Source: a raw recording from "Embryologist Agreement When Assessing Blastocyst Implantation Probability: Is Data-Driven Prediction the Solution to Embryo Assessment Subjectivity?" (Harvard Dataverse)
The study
Time-lapse recordings of single human IVF embryos were graded for implantation probability by embryologists and by a model, and three embryologists gave Gardner scores. This embryo's grades and outcome are not given in its caption. There are no treatment or control groups.

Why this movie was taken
The collection was made to compare how embryos are assessed; this recording was not chosen for a particular event and may be uneventful. It shows one living human embryo in a round culture microwell of a time-lapse incubator (EmbryoScope-type, inferred). Grey is label-free transmitted light at one focal plane, so out-of-plane structures may be blurred or missed; the large ring is the well wall. No treatment is recorded; insemination method and culture conditions are unknown. There are 474 frames, about 15.0 min apart (slightly uneven), from 0.4 h to 118.8 h on the instrument's clock (zero inferred to be insemination); frames 100, 200, 300 and 400 are 25.2, 50.2, 75.2 and 100.2 h. Pixel size is unknown. A final part with no embryo in view was cut. Frames were shrunk, corner labels blanked, with fixed contrast and no registration. Abrupt whole-field changes of position, focus or brightness are probably from the instrument or dish handling.

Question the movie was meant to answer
How does this embryo's appearance change over the recording, when do any changes occur, and what could an observer use to grade it?

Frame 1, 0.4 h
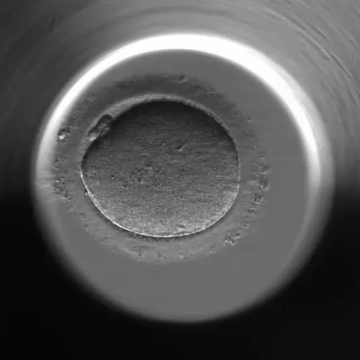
This is a single human egg at the start of development, one large cell stocked with maternal mRNA, protein and mitochondria that must carry it through its first divisions. The zona pellucida, a glycoprotein coat, surrounds it as a thick shell, and the small clumps on its ragged outer face are probably remnants of cumulus-corona cells. In the narrow perivitelline space sits a lumpy, elongated body, most likely the first polar body, slightly fragmented. It indicates that meiosis I is complete and that the egg had reached metaphase II.

Normally, sperm-triggered calcium oscillations release that arrest: a second polar body is extruded, two pronuclei form and later disappear, and cleavage follows. Human embryos typically activate their own genome strongly around the 4- to 8-cell stage, then compact and form a blastocyst with inner cell mass and trophectoderm by about day 5. The recording tests whether and when this embryo passes these steps, and how evenly, which is what graders use.

At 0.4 h the cell is undivided, with evenly granular cytoplasm and no visible pronuclei, as expected this early. Fertilization itself cannot be confirmed. The near-bare zona suggests early denudation, probably for ICSI; the short streak in the cytoplasm cannot be identified as sperm.

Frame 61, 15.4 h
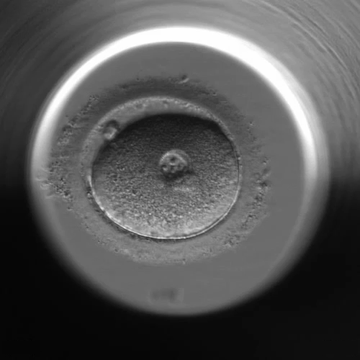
The egg has left meiotic arrest and become a pronuclear-stage cell. A vague disturbance appears in the middle of the cell from about 3.4-3.9 h and persists. Separately, by about 5-6 h, a pronucleus takes shape between it and the cortex, moves inward to meet it by about 8-10 h, then grows and gains a crisp outline by 15.4 h. Inside are several round nucleolar precursor bodies, where compact RNA-processing material gathers. The growth probably reflects chromatin decondensation and nuclear import, with DNA replication likely under way.

Only one pronucleus is clear. The persisting disturbance, now a shadow just beside it, could be a second one out of focus, so normal two-pronuclear fertilization is plausible but unproven; a single pronucleus could also mean parthenogenetic activation. The inward movement fits microtubule-driven migration, which normally brings the two parental pronuclei together.

Mostly between about 2 and 3.4 h, the cell also shrank from the zona, losing nearly a tenth of its diameter and widening the perivitelline space on the polar-body side, as is usual after activation. The polar body became shorter and rounder; no distinct second one is resolved, and the cell has not cleaved.

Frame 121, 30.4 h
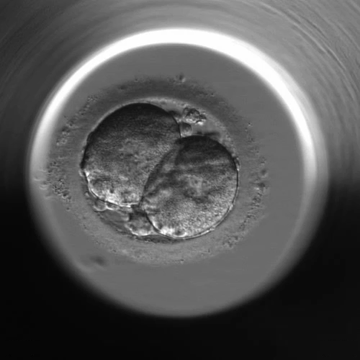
The zygote has completed its first mitosis and is now a two-cell embryo. The shadow noted at 15.4 h resolves by 17.9-20.4 h into a second pronuclear outline overlapping the first, so single-pronucleus activation is now less likely and two-pronuclear fertilization well supported.

Both pronuclear outlines persist at 20.4 h but are lost by 20.7 h, as expected when their envelopes break down. The cell elongates at 22.4 h and two blastomeres are present at 22.7 h. Spindle assembly, chromosome separation and actomyosin cytokinesis therefore fit within about 2 h, close to the median of about 2.7 h in one human series [PMC12883498], and the division falls somewhat earlier than the roughly 25-27 h typical of human embryos. At 25.4 h the rounded cells have shifted and one shows a nucleus, meaning it has returned to interphase.

The daughters look similar in size, without obvious unevenness. Small membrane-bound bodies lie at both ends of the cleft at 22.9 h and are conspicuous by 27.9-30.4 h, probably cytoplasmic fragments pinched off by unstable cortex, though the polar body, no longer at its former place, may be among them. Their apparent scarcity at 25.4 h could reflect the focal plane. Graders would count early cleavage and evenness in its favour, and mild fragmentation against it.

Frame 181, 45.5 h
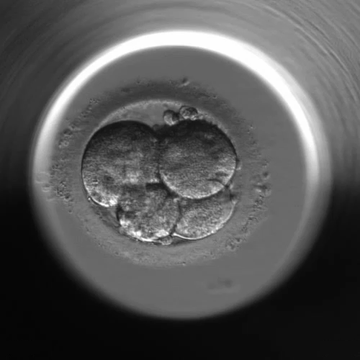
The embryo has passed through its second cleavage and has begun its third. One blastomere divides first, giving three cells at 32.2 h, with the other still large and undivided. By 32.9 h that cell has become smaller as a darker cell appears partly behind it, so the two second-cycle divisions lie about 0.7 h apart and make a tetrahedral four-cell embryo. The blastomeres then held this arrangement for about 12 h, as expected of interphase. A single nucleus is visible in one cell at 37.9 h and in another at 40.5 h, with no multinucleation evident in those two.

At 44.9 h, two smaller cells replace the single cell opposite the perivitelline cluster of polar-body or fragment material. Its neighbour becomes rounder and more sharply bounded, and its nucleus is no longer visible. One blastomere has therefore divided and another is probably entering mitosis. If the hidden cell persists, the embryo has five cells, so its present size differences reflect staggered division. The fragments on the dividing side are less exposed, perhaps covered by moving cells, and another small body appears beside the cluster. Graders would note continued early cleavage, nearly synchronous second divisions, mild fragmentation and uncertain symmetry.

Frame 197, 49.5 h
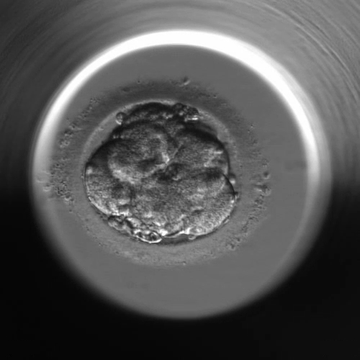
The embryo has advanced through most or all of its third cleavage, in a closely spaced wave. The blastomere beside the earlier-divided pair is replaced by two overlapping cells at 45.7 h. The sharply rounded cell then divides at 46.5 h, placing one daughter in the perivitelline space near the fragment cluster. Its rounding at 45.5 h was therefore probably mitotic entry. Three visible divisions thus follow one another within about 1.6 h. Six cells are distinguishable at 46.5 h; if the hidden blastomere persists, there are at least seven, or eight if it too has divided. That would be early for a human embryo: about 26 h after the pronuclei faded, against a median of about 32 h to eight cells in one series [PMC12883498].

From 47.5 h the daughters relax, flatten and press together, blurring their borders. This probably reflects cortical tension falling after mitosis and renewed adhesion; partial outlines remain at 49.5 h, so it is not established compaction. Small bodies appear beside the displaced daughter by 47.5 h and line the opposite edge by 49.5 h, probably new or newly exposed fragments. Graders would note rapid, fairly synchronous cleavage against increasing visible fragmentation.

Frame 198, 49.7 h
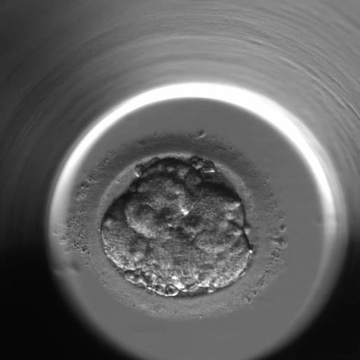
The embryo shows no clear developmental step in these 15 minutes. The well, zona and embryo shift together, so the displacement comes from the dish or instrument rather than from cell movement, and the blastomeres keep nearly the same arrangement inside the zona.

The cells remain pressed together with scalloped outer edges and partial internal outlines, and none has newly rounded up or cleaved. This fits blastomeres settling into interphase after the third-cleavage wave, with adhesion growing but compaction not established. A curved border within the cells on the side away from the earlier-divided pair is somewhat clearer, but a slight focus change could explain that as well as cell reshaping.

The small bodies persist beside the displaced daughter and along the opposite edge, where several now look like discrete round vesicles. Their persistence supports true fragments rather than transient blebs, though one interval cannot show whether they are increasing. A grader would change little here.

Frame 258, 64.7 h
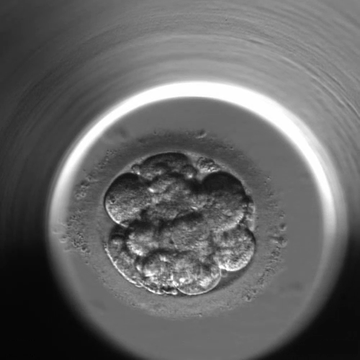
The embryo has left a long interphase and entered its fourth cleavage, heading from roughly eight cells towards sixteen. Until about 57.2 h the blastomeres stayed broadly pressed together, with only slow rearrangement. By 59.7 h the cells farther from the polar body have sharper outlines, and by 62.2 h deep grooves separate rounded blastomeres. At 64.7 h about ten smaller, bulging cells can be distinguished, with others probably out of focus.

Mitotic rounding, driven by rising cortical tension and reduced adhesion, probably explains the loosening. Because it spans hours and individual mitoses are short, the divisions are probably staggered. Stress-related loss of adhesion alone would not explain the smaller, more numerous cells. The reversal supports the earlier view that the 49.5 h contacts were not compaction.

The polar-body-side fragments persist; those opposite are less exposed, perhaps covered or reabsorbed. Graders would credit continued cleavage but note uneven apparent cell sizes and fragmentation. Genome activation is expected around now but cannot be seen here.

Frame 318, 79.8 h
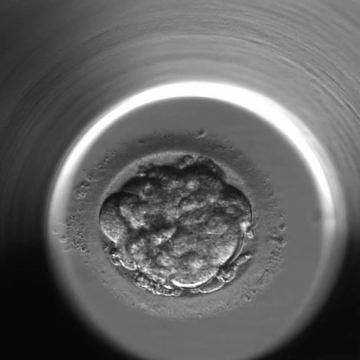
The embryo has compacted into a morula, the first step towards separating outer from inner cells. From 67.2 to 72.2 h the bulging blastomeres flatten together, the grooves between them fade, and the mass draws away from part of the zona. Compaction is attributed to actomyosin tension at the outer surface, with E-cadherin adhesion holding cells together. Unlike the transient contacts at 49.5 h, this tightening reshapes the whole mass.

From about 75.7 h cells round up and bulge at the edges again, and some outlines return. One cell has stayed protruding from the mass since before compaction; two overlapping cells take its place from about 76.7 h and are separated by a clear groove at 78.2 h, so it has divided. By 79.8 h the mass has a finer, lumpier texture. The loosening therefore accompanies at least one division, with more staggered mitoses likely, though focus could contribute elsewhere. Part of the divided pair still protrudes, incompletely compacted. No cavity is clear.

Fragments now line much of the periphery, left outside the mass; those lost from view at 64.7 h were therefore probably covered, at least in part, rather than all reabsorbed. Graders would credit fairly early compaction but note the excluded material and protruding cells.

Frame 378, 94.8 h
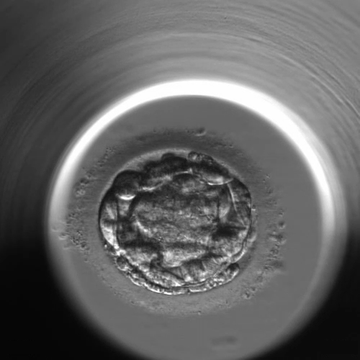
The embryo has begun cavitation, turning from a morula into an early blastocyst. At 82.3 h it consists of many smaller cells, supporting division as a cause of the outlines that returned by 79.8 h. Clefts open by 84.8 h, and a smooth, clear pocket lies under the rim by about 86.7 h, beside where the protruding cells sat. By 89.8 h thin, stretched cells border it.

The first cavity does not fill steadily. Between 90.2 and 90.5 h the pocket shrinks to a sliver and the cell mass pulls back from the fragments; by 91.7 h the pocket has reopened. So quick a loss suggests escape of fluid through an immature seal, contraction of the cells, or both, followed by renewed pumping. More spaces appear elsewhere by 92.3-94.8 h; several pockets may be merging, or one irregular cavity may be crossed by cells. In mammalian embryos, outer cells seal with tight junctions and pump sodium inward, and water follows; probably the same is happening here, with pressure flattening the future trophectoderm.

The central granular area at 94.8 h could be inner cell mass or trophectoderm seen face-on. The embryo now fills more of the zona, pressing fragments against it, without obvious zona thinning. Graders would credit fairly early cavitation, but inner-cell-mass and trophectoderm grades would be premature.

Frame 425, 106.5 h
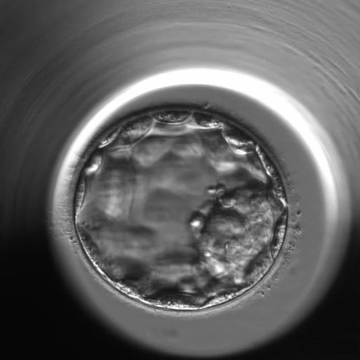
The embryo has become an expanded blastocyst, with an inner cell mass now distinct from the trophectoderm. Separate pockets persist at 96.8-98.8 h, then merge into one large cavity between about 102.5 and 104.5 h. The embryo's diameter grows nearly 40%, roughly 2.5-fold in volume if spherical, but not steadily. Between 100.5 and 101.0 h the blastocyst contracts by about 5% in diameter, or 13% in volume, pulling back from part of the zona, and regains its size by about 102.2 h. Such a small, quickly reversed loss counts as a weak contraction rather than a collapse [PMC10546075]. Ion pumping and water entry behind sealed junctions probably drive the refilling and the fast growth that follows.

The pressure stretches trophectoderm into flat cells that bulge where they are thickest, and visibly thins the zona. Fragments are squeezed into a thin layer against it; no hatching is visible.

The granular central mass lies against one wall by 104.5 h and is more compact at 106.5 h. Inner cell mass is therefore the likelier reading of the area at 94.8 h, brought to the side by cavity merging or rotation. Round bodies in or beside the cavity from 102.5 h are probably extruded cells or debris.

Graders could now assign about Gardner expansion 4, with a cohesive inner cell mass and a continuous, many-celled trophectoderm as favourable features, against the brief contraction.

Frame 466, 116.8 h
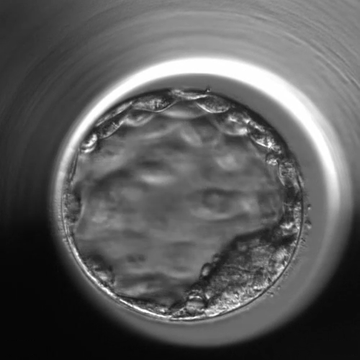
The blastocyst contracts sharply, then refills and grows beyond its earlier size while its inner cell mass settles into a broad, compact cap. Expansion continues to about 107.6 h. Between about 108.3 and 108.8 h the diameter drops by about 10%, a loss of roughly a quarter of the volume if spherical: the trophectoderm cells thicken and a gap opens under the zona. Size recovers over the next 2-3 h and ends at 116.8 h about 15% greater in diameter than at 106.5 h, roughly 1.5-fold in volume. Sudden leakage through trophectoderm junctions, cortical contraction, or both could cause such a fall; renewed pumping behind a resealed wall would explain the recovery. By a criterion of more than half the volume lost, this is a contraction, not a collapse [PMC6993169].

During the contraction the inner cell mass changes from a lump projecting into the cavity to a broader cap lying further along the wall, flatter and smooth-edged by 113.3-116.8 h. Rotation of the shrinking embryo probably contributes; adhesion and later wall stretching may spread it too. Hypoblast sorting may be starting but cannot be seen. Most loose bodies on its surface become inconspicuous, while rounded, vacuole-like bodies appear at its edge from 115.0 h, possibly dying cells or trapped debris.

Trophectoderm remains continuous and many-celled, and the zona thins further without visible hatching. Graders would probably keep expansion 4, with favourable inner-cell-mass and trophectoderm grades, noting the contraction and residual debris.

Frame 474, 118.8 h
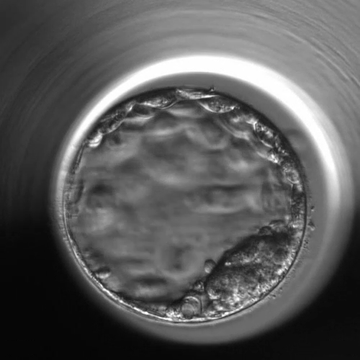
The blastocyst holds its expanded state, with the trophectoderm seal apparently intact. Diameter rises only about 1-2% over two hours, much slower than the preceding growth, and there is no collapse. Fluid pumping may now be nearly balanced by leakage and by resistance from the stretched wall and thinned zona, though this interval is short. Trophectoderm cells shift and flatten slightly but remain continuous, and no cell crosses the zona.

The inner cell mass stays cohesive and becomes a little more domed, with a sharper boundary at the end near the vacuole-like bodies. Tightening, slight rotation or focus could each explain this. Those bodies persist, and a small cluster of rounded bodies becomes visible at its opposite edge by 118.5-118.8 h, probably extruded or dying cells, or debris. Hypoblast sorting still cannot be assessed.

The recording ends with an unhatched blastocyst, about Gardner expansion 4 with favourable cell lineages. Graders would weigh its early cleavage, compaction and cavitation against fragmentation and residual debris; implantation remains unknown.

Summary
A fertilized egg develops first on maternal stores, dividing without growing; later its own genome takes over, and its cells adhere, polarize and pump fluid to build a blastocyst. Genome activation and polarization are known from other work and cannot be seen here.

This embryo formed a visible pronucleus by about 6 h and two overlapping outlines by 17.9-20.4 h, which faded by 20.7 h. It was two-celled at 22.7 h, three-celled at 32.2 h and four-celled by 32.9 h. A clustered third cleavage at 44.9-46.5 h brought it to at least six visible cells, probably seven or eight. After a long interphase it divided again at about 59-65 h and compacted at 67-72 h, leaving fragments outside; a protruding cell divided at about 76-78 h. A clear pocket appeared by about 86.7 h and one large cavity by 104.5 h, probably through ion pumping and water entry behind sealed trophectoderm. Filling was interrupted by three quick contractions, at about 90.5, 100.8 and 108.8 h, each followed by refilling. Growth of the cavity thinned the zona, while the inner cell mass became a compact cap against the wall. The embryo ended at 118.8 h expanded and unhatched.

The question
The movie answers this partly. The sequence and approximate timing of change are clear: one cell at 0.4 h, asynchronous cleavage at 45.5 h, many rounded cells at 64.7 h, cavitation at 94.8 h and an expanded blastocyst at 118.8 h. An observer could grade pronuclei, cleavage timing, evenness, fragmentation, compaction, cavitation and contractions, then expansion, inner cell mass and trophectoderm. I would give about Gardner expansion 4 with favourable lineages, against fragmentation, residual debris and repeated contraction. One focal plane leaves exact cell counts, multinucleation and a second polar body uncertain. Chromosome content and implantation cannot be judged, and this embryo's assigned grades are not available for comparison.

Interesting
First, the blastomeres pressed together from about 47.5 to 57 h, then rounded up before true compaction. Adhesion may precede the contractility needed to hold it, with mitosis releasing the contacts. I am fairly sure of the reversal, but unsure of the cause. Imaging E-cadherin, myosin and chromosomes in donated research embryos would test it.

Second, fragments were left outside at compaction and later pressed against the zona. The embryo may be discarding material that cannot adhere, possibly including chromosomes. The exclusion is clear; its contents are unknown. DNA staining and separate sequencing of fragments and embryo would show them.

Third, the cavity shrank abruptly three times, about 8-10 h apart, and refilled. The last contraction took roughly a quarter of the volume within about half an hour and was regained over 2-3 h. Leakage through junctions, cortical contraction or both could explain this; the mechanism in human blastocysts is unsettled, and strong collapse has been linked with fewer euploid embryos and pregnancies, while weak contraction may be harmless or even helpful [PMC10546075]. I am sure of the contractions, less so of the volumes, since shape was measured in one plane. Volume imaging with a tracer for leaks, or with pump or myosin inhibition in research embryos, could separate these.

